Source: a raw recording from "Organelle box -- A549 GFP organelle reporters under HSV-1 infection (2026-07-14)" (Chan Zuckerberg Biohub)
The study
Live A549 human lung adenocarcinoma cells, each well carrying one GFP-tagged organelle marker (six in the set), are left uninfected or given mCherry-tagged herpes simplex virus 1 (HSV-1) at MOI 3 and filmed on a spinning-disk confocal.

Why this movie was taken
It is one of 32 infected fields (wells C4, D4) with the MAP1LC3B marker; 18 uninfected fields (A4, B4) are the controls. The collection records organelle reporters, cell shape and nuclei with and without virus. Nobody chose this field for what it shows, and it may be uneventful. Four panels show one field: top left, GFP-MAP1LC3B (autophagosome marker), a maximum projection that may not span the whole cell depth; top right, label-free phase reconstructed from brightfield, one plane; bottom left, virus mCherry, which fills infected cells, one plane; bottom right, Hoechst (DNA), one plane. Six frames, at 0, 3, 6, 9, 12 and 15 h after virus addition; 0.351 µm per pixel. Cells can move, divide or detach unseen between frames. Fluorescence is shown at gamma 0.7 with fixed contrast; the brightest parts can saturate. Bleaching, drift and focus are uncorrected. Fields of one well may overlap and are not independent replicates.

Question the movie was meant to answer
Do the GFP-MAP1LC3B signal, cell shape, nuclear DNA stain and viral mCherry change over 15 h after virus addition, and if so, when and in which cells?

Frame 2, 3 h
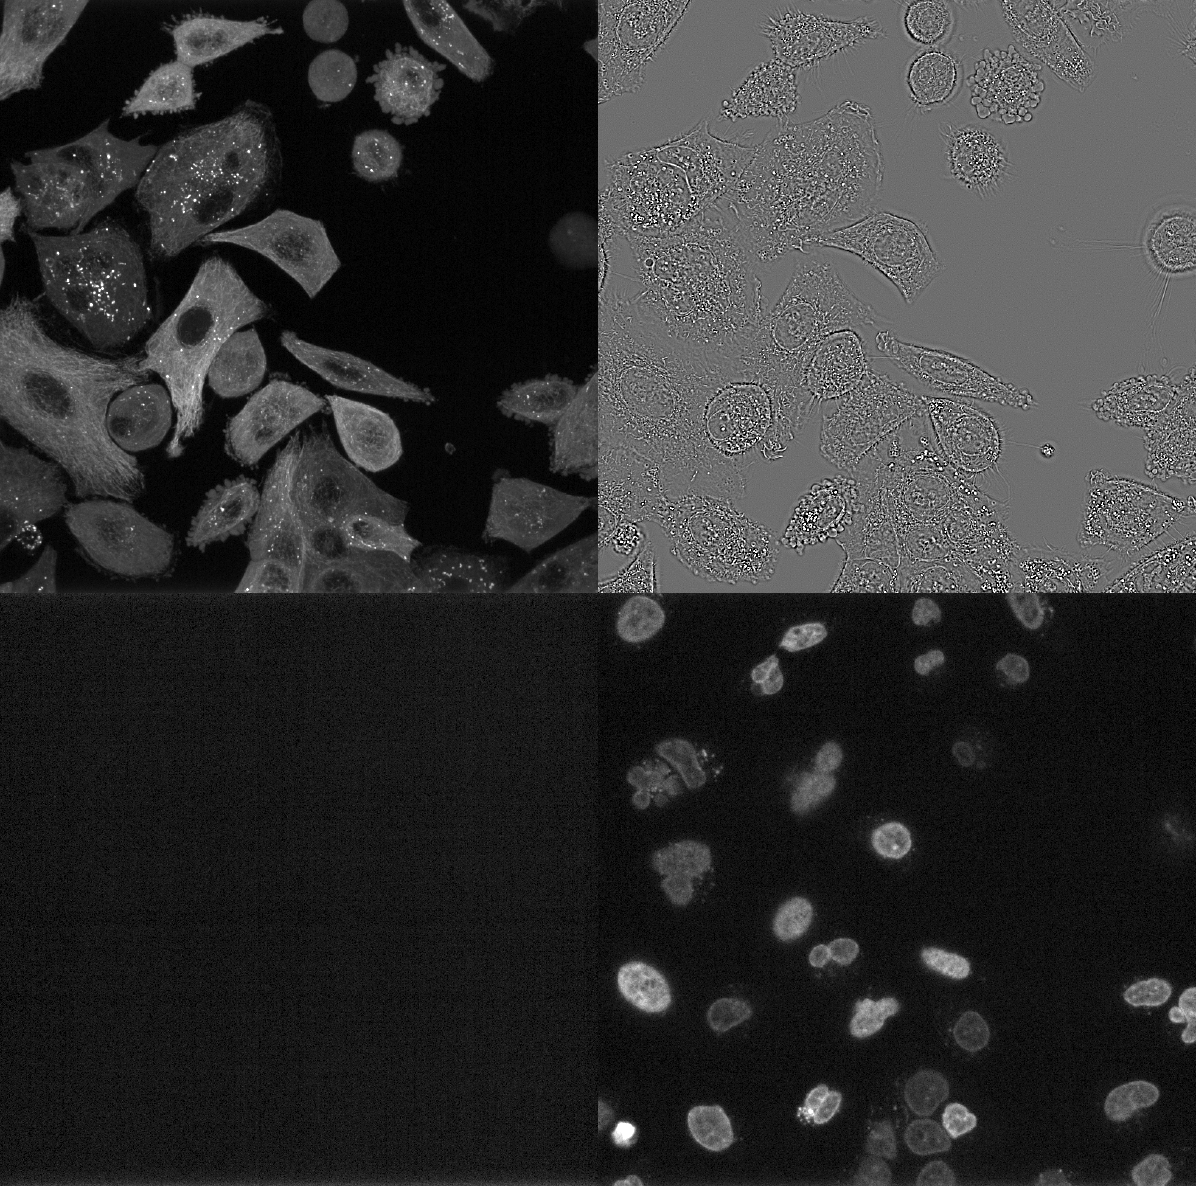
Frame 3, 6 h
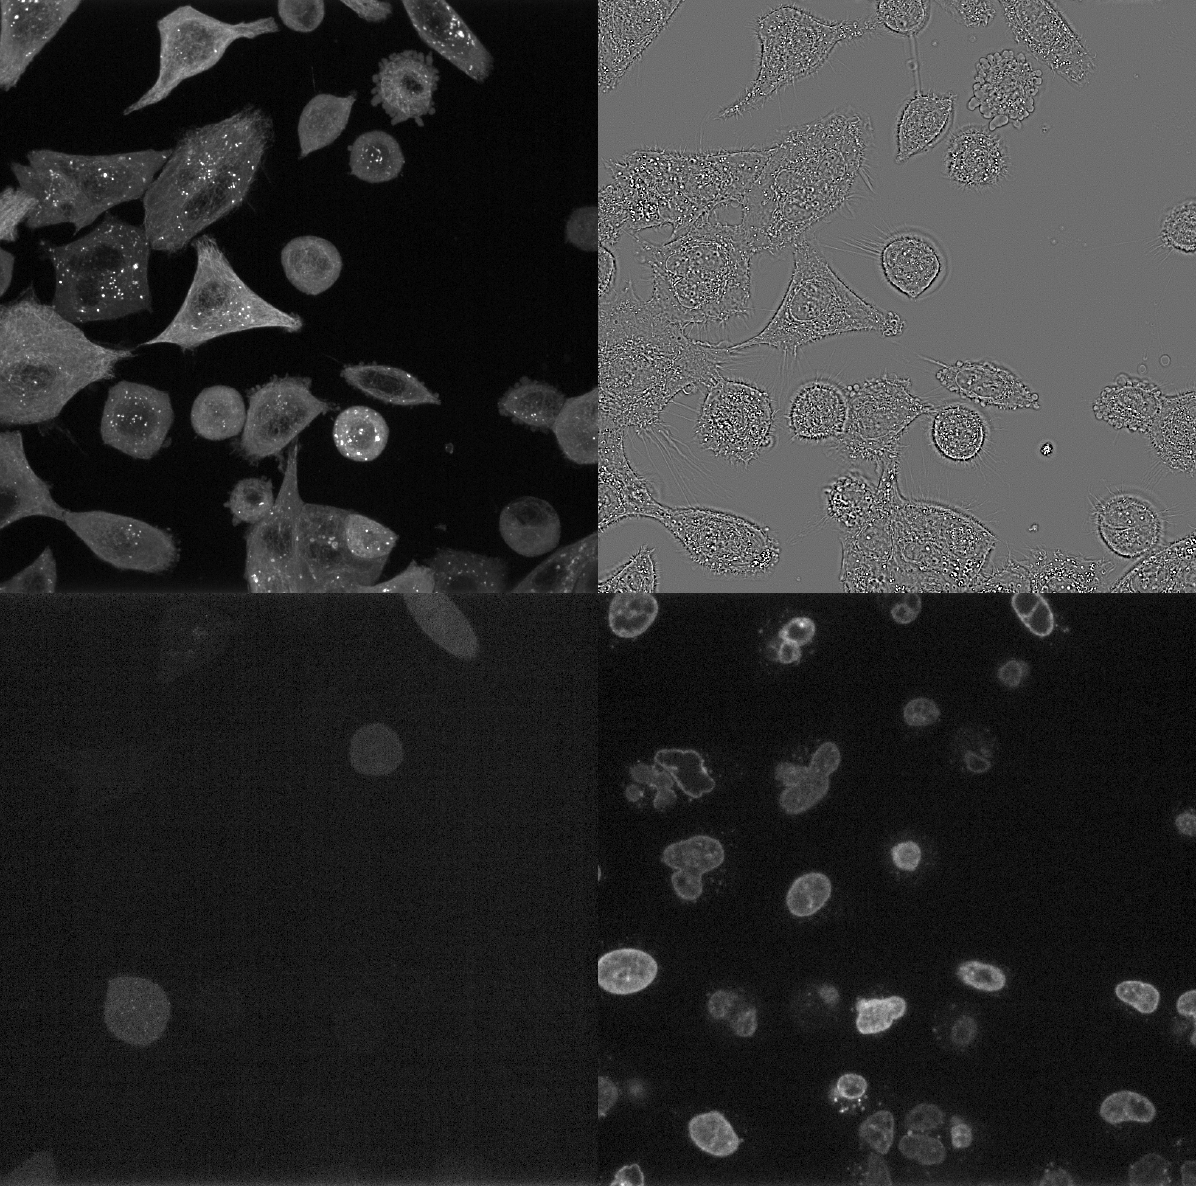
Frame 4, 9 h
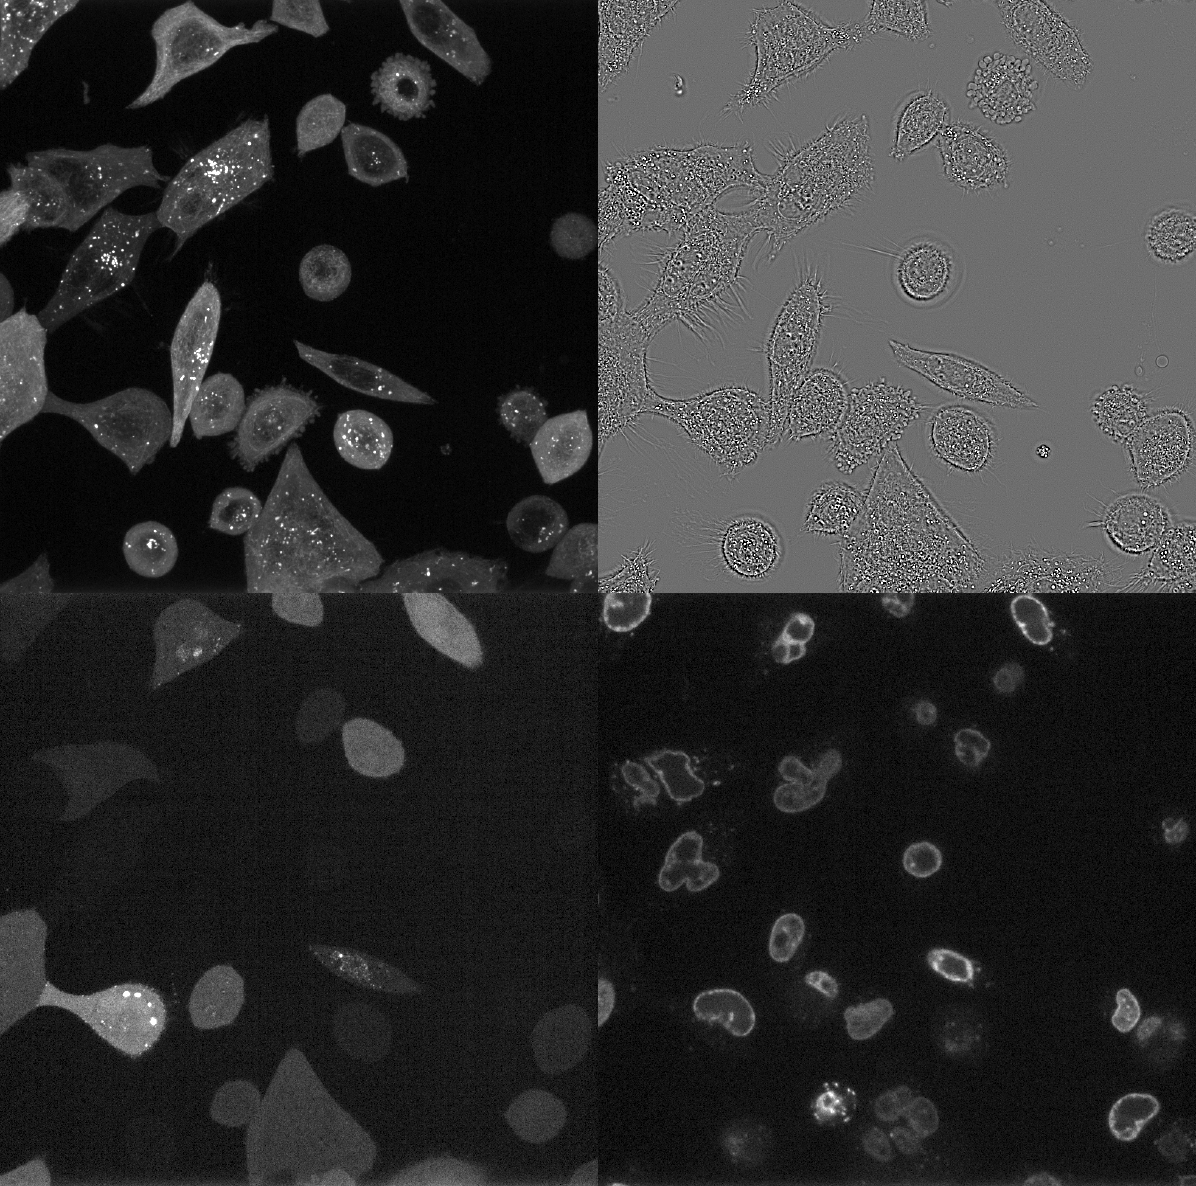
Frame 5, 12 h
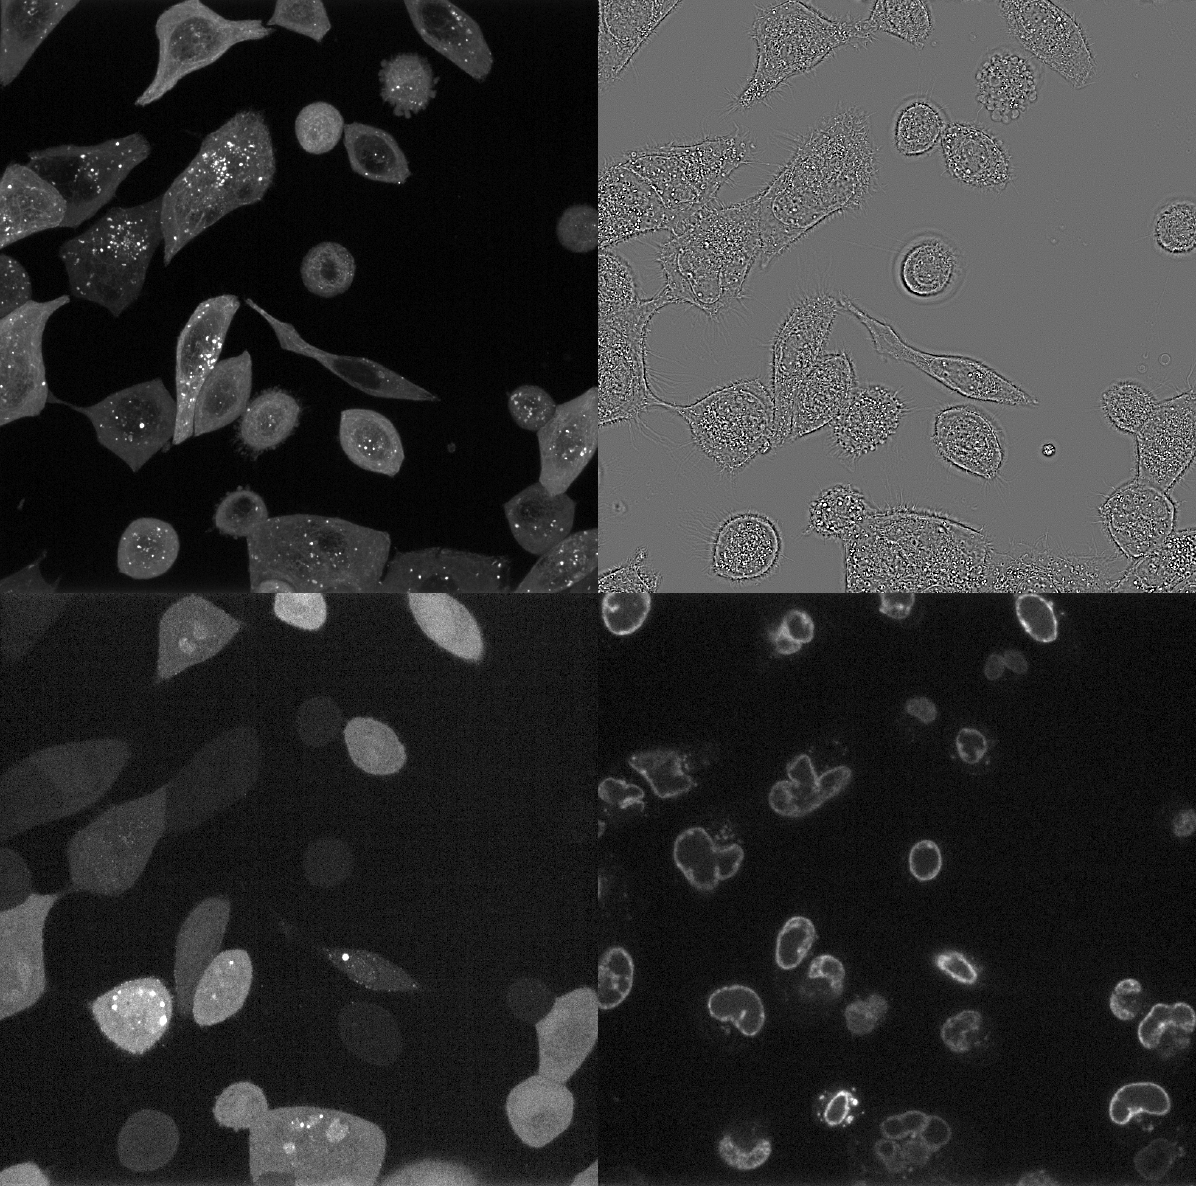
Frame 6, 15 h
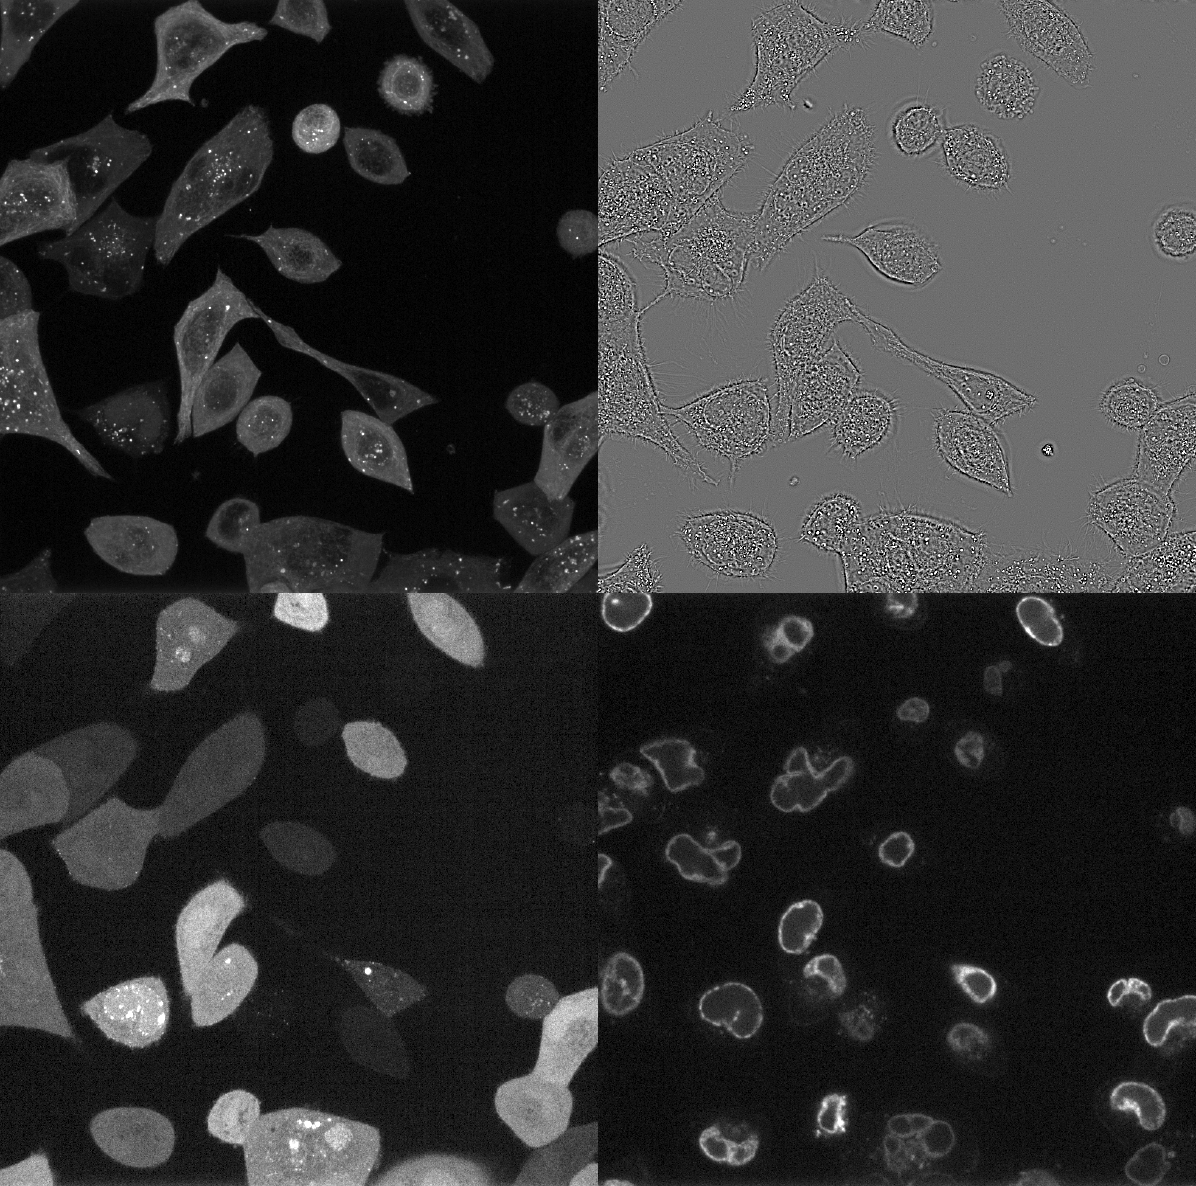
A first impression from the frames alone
Early rounding is followed by respreading as viral mCherry accumulates. Seen: several cells that were balls at 6 or 9 h are angular or spread by 9-15 h while carrying mCherry, and total cell coverage stops falling after 9 h. HSV-1 cytopathic effect is usually described as progressive rounding, so contraction before the reporter followed by recovery during expression is unexpected. Inference: the early phase may be a transient response to virus entry or the inoculum, with later adhesion recovering or being promoted by viral proteins. Respreading cells range from faint to clearly positive, so a dose relation is not established.

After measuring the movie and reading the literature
Some herpes-infected cells ball up, then re-flatten
After herpes simplex virus was added, lung cancer cells in all four fields examined pulled in, and ten individually followed cells that had become balls stretched out again around the time the virus's red reporter appeared, but whether the virus causes the re-flattening was not tested.

What would settle the cause, mock or UV-inactivated inoculum, a replication block and blind tracking of all fields, could not be run. What follows is therefore a description of cell shape.

The infected cells pull in. GFP-covered area falls between 0 and 9 h in 4 of 4 infected fields (51% to 30% in this one) and rises in 2 of 2 uninfected fields. The record does not say whether controls received mock inoculum.

Each of the four cells the first reader named does what was claimed. They become smooth balls (aspect about 1.05), then lemons, spindles or polygons (1.6-1.7 by 15 h), with area 39-78% above its minimum. Maximum projection alone could mislead, but single-plane phase agrees. Nuclei stay interphase with a peripheral Hoechst ring, so this is not division.

It is a minority behaviour as far as counted: of 10 round-cell tracks found automatically in the main movie, 4 respread, 3 did not, 1 went from lemon to round, and 2 were lost or merged. The other 3 of 3 infected fields opened each contain at least one such cell. Of ten hand-picked respreaders, two later became round again.

Timing: 9 of 10 were round before mCherry was detectable, and respreading came 0-6 h after onset, median 3 h. In 4 of 10 the two events share a frame and cannot be ordered. Time since rounding predicts respreading as well as reporter onset does. More mCherry does not mean more spreading: cell C respread while barely positive, while bright cells stayed round or slightly oval. Single-plane mCherry at gamma 0.7 is also a coarse clock. The coverage plateau holds in 2 of 4 fields, both in well D4. And by eye one round cell in an uninfected field seems to spread between 3 and 6 h, so spreading from round is not exclusive to infection; the tracker was not run on controls.

I favour an infection-linked contraction with partial recovery in a subset (about 55%). First rounding was staggered over 3, 6 and 9 h, which fits individual infection clocks better than one handling shock, but recovery from treatment or resumed ordinary spreading remains possible. 'Respreading as mCherry accumulates' is true of the cells counted; 'viral proteins promote adhesion' is untested.

The nearest paper opened reports that vaccinia contracts cells by about 3 h 40 min, after which they respread as viral F11 falls (PMC5425256). HSV-1 pUL7-pUL51 maintains focal adhesions (PMC5215335), an untested candidate. What is left as new is the sequence in HSV-1-infected A549 cells; ten limited searches found no earlier report. It is a new example of a known kind.

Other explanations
1. Recovery from inoculum, medium or handling, or the general spreading tendency of these cultures resuming (about 20%). For: both controls spread throughout, one round control cell seems to spread, mock treatment of controls is not stated. Against: controls do not contract first; new rounding still begins at 6-9 h in infected fields.
2. Viral expression itself drives re-adhesion (about 12%). For: timing near onset; pUL7-pUL51 stabilises focal adhesions (PMC5215335). Against: no dose relation, bright round non-responders, order unresolved in 4 of 10.
3. Chance shape fluctuation of loosely attached cells, picked by eye (about 8%). For: E and J round again, (318,127) goes from lemon to round, selection not blind. Against: 4 of 4 cells named beforehand confirmed.
4. Mitosis and daughter spreading (about 2%). Against: interphase nuclei, one cell in and one out, balls lasting two frames or more in several cells. Mitotic figures account for late balls in A_4_7; B_4_7 Hoechst was not checked.
5. Imaging or tracking error (about 3%). Maximum projection gives a silhouette and may miss thin edges outside its depth, but phase, a separate single plane, agrees for A-D. Single-plane mCherry changes with height and focus, so onset could shift by a frame, and gamma 0.7 makes grey levels non-linear. Three-hour sampling hides order and possible identity swaps; touching cells (O) are the weakest.

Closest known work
Nearest: PMC5425256 (opened by passages). Vaccinia contracts HeLa cells, maximal at about 3 h 40 min, then they respread; contraction follows F11 expression, respreading its loss. Same: early contraction then respreading in infected cells. Differs: poxvirus, blebbing, an identified viral cause. Left as new: the sequence in HSV-1-infected A549 cells and its timing relative to a reporter, without a cause.
PMC5215335 (opened by passages): HSV-1 pUL7-pUL51 localises to focal adhesions; mutants round faster. Same virus and adhesion theme; passages read show slower rounding, not recovery.
PMC5850386 (opened by passages): alphaherpesvirus cytoskeleton review, US3 and stress-fibre loss; no respreading in the passages read.
PMC5676043 (opened by passages): HSV-1 single-cell time-lapse with size, roundness and motility as predictors; no biphasic shape in the passages read.
PMC5671993 (abstract opening only): HSV-1 expression onset varies by more than 3 h between cells.
PMC5686157 (abstract opening only): M25 needed for MCMV rounding.
From memory, untested: early rounding then relaxation in human cytomegalovirus.

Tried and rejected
- Automatic round-cell linking mis-linked touching cells (a C_4_10 ball to a neighbour); hand-seeded cells were re-measured. Selection is not blind, so the p values (0.014, 0.008) are descriptive and no rate is claimed beyond the 10 main tracks.
- Counts of isolated round blobs: small and dependent on merging; not used.
- Coverage plateau as a general feature: rejected, 2 of 4 fields only.
- mCherry dose relation: rejected.
- Reporter onset as a better clock than rounding: rejected (rho 0.75 against 0.81; SD of lag 2.0 against 1.9 h).
- Not run: mock, UV or inhibitor conditions (absent); 28 of 32 infected and 16 of 18 control fields; the single-cell tracker on control cells. Call budget used up.

